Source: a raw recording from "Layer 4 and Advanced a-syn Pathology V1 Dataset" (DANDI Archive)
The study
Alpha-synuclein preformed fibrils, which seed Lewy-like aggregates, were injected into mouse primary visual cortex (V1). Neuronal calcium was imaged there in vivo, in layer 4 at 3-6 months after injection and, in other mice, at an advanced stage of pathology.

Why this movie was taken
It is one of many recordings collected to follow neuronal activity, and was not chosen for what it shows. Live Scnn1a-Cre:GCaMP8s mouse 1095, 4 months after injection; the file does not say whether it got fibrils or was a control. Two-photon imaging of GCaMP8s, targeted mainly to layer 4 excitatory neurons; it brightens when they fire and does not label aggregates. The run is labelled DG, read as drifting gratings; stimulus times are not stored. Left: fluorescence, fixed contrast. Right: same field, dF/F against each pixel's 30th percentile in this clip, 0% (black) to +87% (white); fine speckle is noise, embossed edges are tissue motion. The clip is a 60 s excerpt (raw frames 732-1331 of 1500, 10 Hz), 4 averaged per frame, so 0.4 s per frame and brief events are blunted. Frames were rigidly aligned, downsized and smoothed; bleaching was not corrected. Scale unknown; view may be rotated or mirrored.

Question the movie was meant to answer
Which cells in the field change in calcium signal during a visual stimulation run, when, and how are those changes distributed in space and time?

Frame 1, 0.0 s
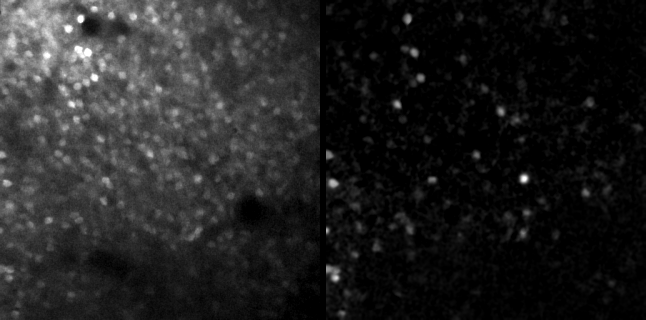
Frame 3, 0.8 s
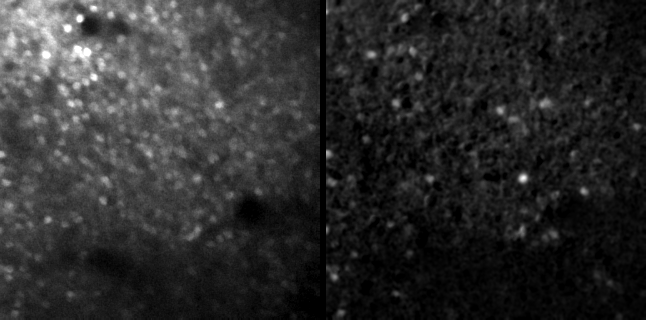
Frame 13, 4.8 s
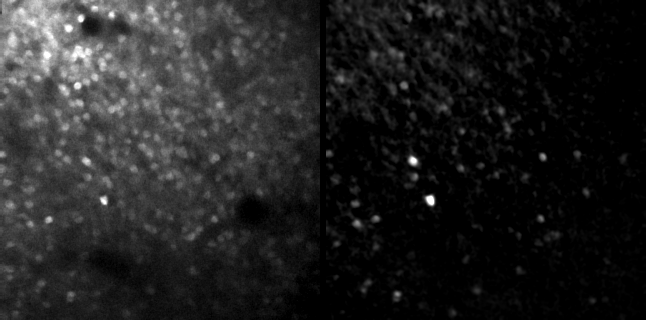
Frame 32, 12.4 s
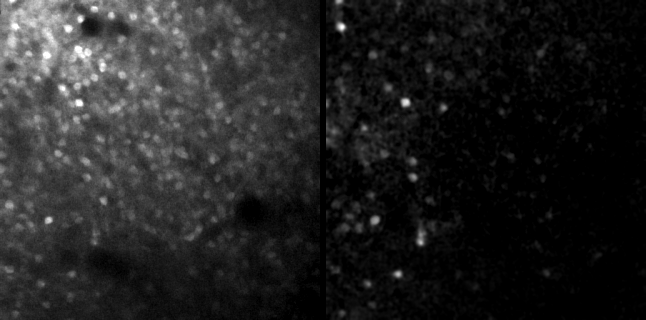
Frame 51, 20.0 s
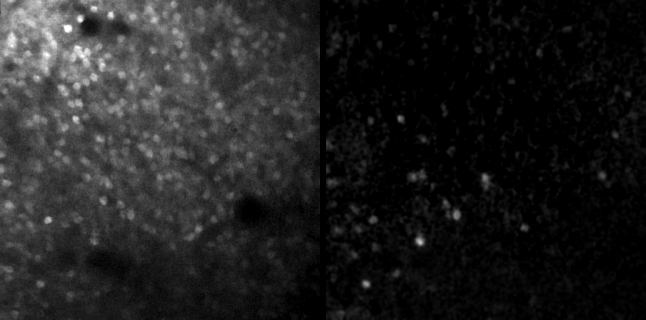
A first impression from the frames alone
Two multi-cell groups reappear tens of seconds apart in nearly the same spatial arrangement. Seen: a group bright at 0.0 s includes a soma below the paired vessels, an adjacent pair beneath it, a mid-field soma and edge cells. The same positions light again at 50.8-52.4 s. A second group appears at about 10-16.8 s: the strong neuron below the paired-vessel group, its smaller companion, a lower-left soma, a mid-field soma and one near the edge. At 56-59.6 s, somata lie at the same positions, with different relative strengths: the lower-left cell is modest the first time and the strongest the second. The notes described the returns as new recruitment. Inference: repeated stimulus directions or a recurring local ensemble could bring the same cells back. The two lags look unequal, about 51 s and roughly 44-48 s, which argues against one simple fixed-order sequence, although some members also fire in between.

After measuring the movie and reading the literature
Some visual-cortex cells light up twice
In one visual-cortex clip, 9 of the 20 cells brightest at 10-17 seconds were again among the 20 brightest at 56-60 seconds, while a second claimed repeat was mostly different cells; slow tissue or focus change could account for part of the likeness.

The claim was that two sets of layer 4 neurons come back tens of seconds later in nearly the same arrangement. The test that would explain it, alignment to grating direction, cannot be run, because stimulus times are not stored. Its nearest substitute, likeness of single 4 s responses, was weak.

The first claimed return, 0 s and about 51 s, does not hold as a group. Five of the twenty strongest cells overlap, and 11% of distant moments in the same clip overlap as much. The brightest neuron at 0 s is silent at 51 s. Four cells do fire both times.

The second return is partial. Nine of the twenty strongest cells at 10-17 s are again among the strongest at 56-60 s; the usual overlap is about two, and 0.55% of distant pairs reach nine. The returning cells listed were quiet at 20-40 s. But the result leans on large-amplitude cells: ranked against each cell's own range, one of twenty is shared. The set chosen early is not significantly raised late (p 0.12), while the reverse holds (p 0.009), and the likeness is mostly in the last 1.6 s.

Its cause is untested. Staggered peaks and compact brightening somata speak for firing, and repeated gratings would bring cells back. But most of the shared signal is slow, fine background texture outside active cells tracks the similarity of cells across the clip (r 0.92), and texture also returns with this group (r 0.51). Removing two texture components erases the match, and removing cubic drift reverses it. A small return of the focal plane would look like this, as would activity of unsegmented cells.

Could processing have made it? Rigid alignment and frame averaging cannot move light between the same somata 44 s apart, but rigid alignment leaves depth changes uncorrected, averaging to 0.4 s blunts timing, the display clips two members, and a 60 s excerpt makes slow drift look like recurrence and shows the second episode only up to the cut.

All five other movies opened also contain windows more alike than shifted traces, at differing lags; only one keeps this after two texture components are removed.

My reading is ordinary reactivation of an overlapping V1 population plus a slow tissue or brain state (about half likely), with focus change the main rival. Recurring V1 ensembles during gratings are established (PMC11015011; PMC8376248). Nothing can be said about synuclein. The full 150 s run with stimulus times would decide.

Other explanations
1. Focus or tissue-position state returning (about 35% as main cause). FOR: background texture outside active cells tracks soma similarity across far window pairs (r 0.92 here, 0.82-0.91 in the other five); B1/B2 texture r 0.51 with independent references, against 0.17 for A; joint dimming is as common as joint brightening in pixels (470 vs 449), and among ROIs more cells are jointly down than up (7 vs 5 at 0.2); texture PC1 is slow and follows the B core (r 0.70); B members correlate slowly (0.57) more than at trial scale (0.20). AGAINST: texture change is modest (SD 0.021 vs 0.077 static); staggered peaks and dF/F of 0.4-1.3 in somata. Texture may hold unsegmented cell activity, and joint dimming may be cells active only at 20-40 s.

2. Repeated grating direction alone (about 10%). FOR: 4 s rhythm, unequal lags as in shuffled blocks. AGAINST: weak trial-locked likeness; the best lag is 40 s (z 2.4 of 13, uncorrected), not 44-51 s.

3. Intrinsic ensemble independent of the stimulus (about 5%): not separable here.

4. Chance and selection by eye: sufficient for A (11.4% of pairs reach its overlap). For B, shifted traces reject independence (97.5% at -0.07 vs 0.25), but that null also breaks shared drift.

5. Cells that are simply large-amplitude: partly true for B, since own-z-score overlap is 1 of 20.

6. Processing: see full report.

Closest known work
Nearest: PMC11015011 (opened, passages): layer 2/3 V1 ensembles found from repeated population vectors during random repeats of eight drifting directions. Same: population vectors recurring within a run of gratings. Differs: known stimulus times, wakefulness tracked, layer 2/3.

PMC8376248 (opened, passages): layer 2/3 V1 ensembles recur in spontaneous and grating-evoked activity, with many members dropping out. Differs: layer 2/3, minutes to weeks.

PMC7092962 (opened, passages): about 90% of layer 4 neurons respond to gratings, so returns are expected. No recurrence analysis in the passages read.

PMC4974656 (opened, passages): weak clustering of similarly tuned V1 cells (about 40 um). Scale unknown here.

PMC8643497 (opened, passages): PFF-seeded mice, S1 layer 2/3, higher pairwise correlation during whisking. Different area and measure.

Left as new: only that a layer 4 field in this dataset shows a partial return; no new principle.

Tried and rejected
- Fixed-order sequence: no common lag across movies.
- Whole-clip correlation by lag: dominated by slow drift.
- Best-match scan with wrap-around shifts found nothing above null (0.40 vs 0.57 and 0.25 vs 0.37). The null was inflated by wrap-around; with lags limited to 16-44 s it was exceeded.
- Independent-trial shuffle: exceeded in 6 of 6 movies but too lenient, since shared motion breaks independence.
- Uniform chance for top-20 overlap (1.1): too low; replaced by within-movie far pairs (mean 2.2-2.3).
- Lateral drift: shifts at most 0.5 px; the 3 matched B spots have zero median offset.
- Texture regression: also raises the null, so its negative is inconclusive.

